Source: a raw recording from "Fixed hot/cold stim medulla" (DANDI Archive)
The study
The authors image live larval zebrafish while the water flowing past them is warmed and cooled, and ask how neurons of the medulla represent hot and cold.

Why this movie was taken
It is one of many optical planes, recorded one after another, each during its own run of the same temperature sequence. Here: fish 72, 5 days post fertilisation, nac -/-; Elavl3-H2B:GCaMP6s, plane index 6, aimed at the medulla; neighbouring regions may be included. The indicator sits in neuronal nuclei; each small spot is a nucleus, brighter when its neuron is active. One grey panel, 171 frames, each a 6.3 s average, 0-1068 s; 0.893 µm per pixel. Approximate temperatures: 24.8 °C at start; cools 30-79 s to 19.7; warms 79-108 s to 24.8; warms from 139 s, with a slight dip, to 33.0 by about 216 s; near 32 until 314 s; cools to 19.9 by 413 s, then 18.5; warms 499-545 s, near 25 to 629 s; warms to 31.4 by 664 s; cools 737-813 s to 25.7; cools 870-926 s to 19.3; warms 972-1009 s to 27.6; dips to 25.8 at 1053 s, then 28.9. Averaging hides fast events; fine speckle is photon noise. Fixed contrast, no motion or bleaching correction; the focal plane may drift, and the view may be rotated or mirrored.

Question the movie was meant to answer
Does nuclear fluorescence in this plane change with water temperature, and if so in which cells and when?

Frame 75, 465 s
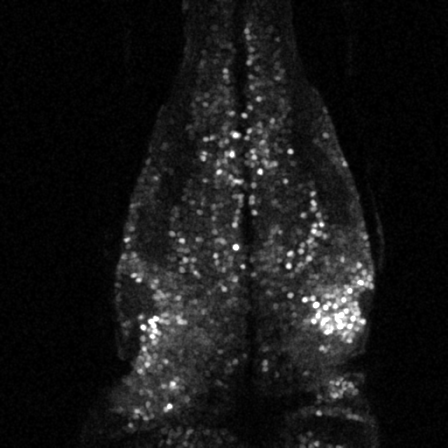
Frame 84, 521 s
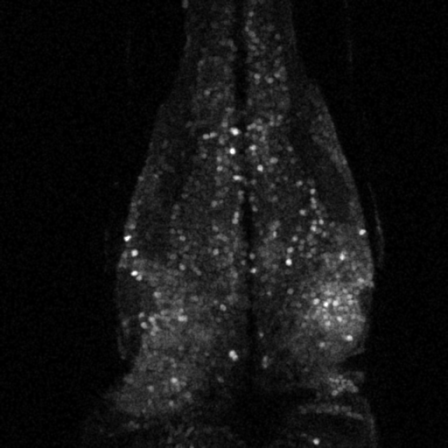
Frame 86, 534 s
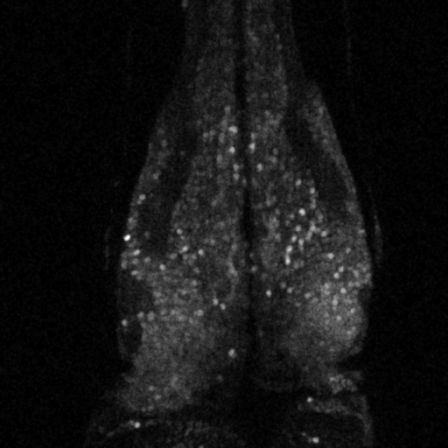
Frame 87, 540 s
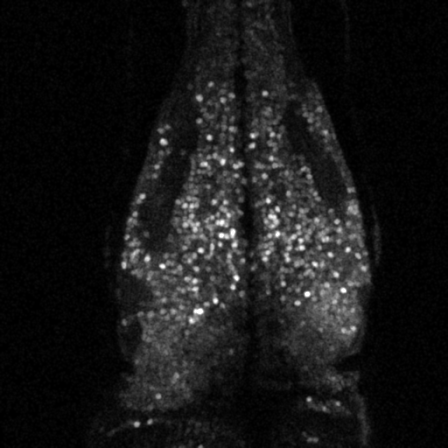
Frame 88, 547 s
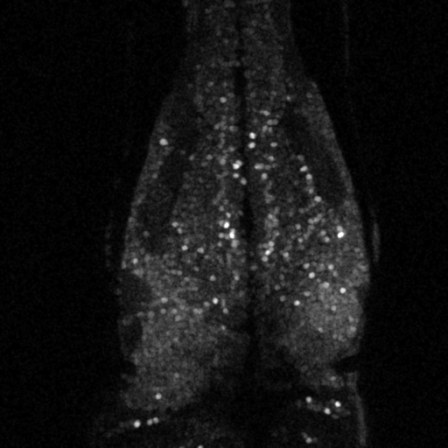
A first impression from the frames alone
Cold-responsive lateral neurons show hysteresis: intense near 21-22 °C while cooling, nearly silent at a similar temperature while warming. Frames: the core is packed with bright nuclei at 396-402 s and still strong at 484 s. By 515-521 s, early in warming, it has only a few bright nuclei over a glow. The same collapse recurs between 974 and 986 s. Midline and chain nuclei stay recognisable through both falls. Established: H2B-GCaMP6s clears slowly, and slow clearance would keep the signal high on warming, opposite to the collapse. Inference: the cells combine a tonic cold signal with a strong direction signal. Rapidly silenced cold afferents or warming-driven inhibition could supply it. An animal leaving cold water would then get an early 'improving' signal. Water temperature is approximate, and skin temperature may differ from it.

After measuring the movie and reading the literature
Cold-responsive hindbrain neurons dim quickly as water warms
In three larval zebrafish, most cold-responsive hindbrain nuclei counted were brighter at about 21.5 °C when the water was cooling than when it was re-warming after a cold spell, which fits neurons that adapt within about half a minute to a minute to recent temperature.

Cold-responsive nuclei in this larval hindbrain go dim very early when cold water warms. In the lateral group, 281 of 323 nuclei across six movies and three fish were brighter at 21.5 °C on cooling than on the second warming, and 279 of 323 on the third. The first, short cold pulse shows it weakly: 213 of 323, with fish 95 at 28 of 62. In the main movie the dense group reads 0.725 at 21.2 °C going down and 0.318 at 21.4 °C going up, over a floor near 0.17. 'Nearly silent' is therefore too strong, and midline and chain-region cold nuclei of this movie share the loop.

Could the recording have made it? Averaging over 6.3 s, smoothing and fixed contrast cannot. Focus does move after warming, by up to about a plane, and temperature-indifferent nuclei dim 17%. But structure during the fall matches the cold plane at 0.89-0.95 in all six movies, and adjacent planes fall together. A late thermometer could add some seconds and would shrink the ratio, but no single delay closes the loops. Slow indicator clearance acts the opposite way.

The interpretation needs adjusting. Instead of a tonic signal plus a separate direction signal, cells that compare present temperature with a running average of roughly 20-55 s describe the lateral data best in most tests. Fitted on one half of the recording and tested on the other, adaptation beat a rate signal in 10 of 12 tests and a fixed lag in 12 of 12. It also led when only depth-matched frames were kept, 6 of 6. Two results go against it: fish 73 favoured the rate model in one direction, and fish 72 plane 0, with 22 nuclei, defeated every model from early to late. A rate signal keeps about 25%. The two are relatives, and only ramps at several speeds would separate them. I dropped two attractive arguments: the small first loop, confounded by indicator clearance, and memory at constant 25 °C, confounded by depth.

What is seen is dimming and its dependence on recent temperature. Cause is untested: no afferents or inhibitory neurons were imaged apart, and no behaviour was measured, so an 'improving' signal to the animal is speculation.

The nearest opened paper describes mouse cold nerve endings that fire on cooling, adapt, and fall silent on re-warming, explained by TRPM8 desensitisation (PMC4591370). Inheriting that input is the simplest inference. What remains new is a central zebrafish case. The source paper was not found, so whether its authors plot this is unknown. Solid, replicated, and mostly expected.

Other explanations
1. Tonic cold plus an instantaneous direction (rate) signal, close to the first reader's reading: 25%. For: in-sample R² 0.888-0.959; wins 2 of 12 held-out tests. Against: loses 10 of 12. It overlaps with adaptation, a leaky form of the same computation; ramps at several rates would be needed and are not in these data.
2. Thermistor or water lag: 5% as main cause. For: a late sensor gives this loop direction, and a 12 s shift cuts the main ratio to 1.4. Against: the closing shift differs within one recording (main 6, 18, 8 s; fish 95 0, 26, 4 s); lag loses to adaptation in 12 of 12 held-out tests. Fall timing is only moderate evidence: the last point above 85% was 490-509 s for a turn near 499 s, partly because the signal was already sagging.
3. Focal shift: 5% as main cause, a modest contributor. For: the plane moves on warming, and 77 indifferent nuclei dim 17%. Against: structure is preserved during the fall in 6 of 6 movies, and adjacent planes 3 and 4 fall together.
4. Indicator kinetics or temperature-dependent brightness: under 2%. Slow clearance acts the opposite way (established); pure brightness would make no loop.
5. Warming-driven inhibition instead of afferent silencing: not separable here; compatible with the adaptation description. The global burst at 540 s follows the fall, so it is not the cause.

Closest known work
Nearest, opened: PMC4591370. Mouse corneal cold nerve endings fire strongly on cooling, adapt, and fall silent on re-warming; a model attributes the hysteresis to slow TRPM8 desensitisation (captions of Figs 1, 2 and 7 describe this). Same: sign, adaptation, silencing on warming, hysteresis. Differs: peripheral endings in mouse, spikes, silence of seconds. Left as new: only that central hindbrain nuclei of larval zebrafish show the same behaviour on slow water ramps.
PMC12151342 (opened in passages): in larval zebrafish, swim generation depends on the derivative of temperature. Same: species and sensitivity to temperature change. Differs: behaviour and modelling, no cold-cell imaging in the passages read.
PMC4843090 (not opened, abstract): insect thermoreceptors excited by cooling and inhibited by warming.
PMC10624821 (not opened, abstract): Drosophila second-order thermosensory neurons show ON transients that track temperature change.
PMC9831669 and PMC8374708 (not opened): mouse inhibitory dorsal-horn neurons set cold sensitivity; lamina I encoding of skin stimuli.

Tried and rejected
A single time shift to close all loops: failed. Lateral-specific hysteresis: rejected for the main movie. The small first loop as evidence for adaptation over rate: dropped, because that fast ramp reaches 21.5 °C sooner after the turn, leaving less time for the indicator to clear. In that first pair some groups even reverse: midline 0.16/0.34 in fish 72 plane 3 and 0.17/0.47 in fish 95.
Slow memory at a constant 25 °C (post-cooling against post-warming 0.25 against 0.09 in main lateral nuclei): confounded by depth. Matching plane 4 after warming to plane 3 after cooling left a lateral gap of 0.77 against 0.62, with 82% of 56 nuclei in that direction, but non-cold nuclei also differed (0.66 against 0.42). Plane 0 shows almost no such difference (0.10 against 0.08). Not claimed.
Global structural correlation across holds as a depth gauge: partly confounded by activity, supplemented by cross-plane matching.

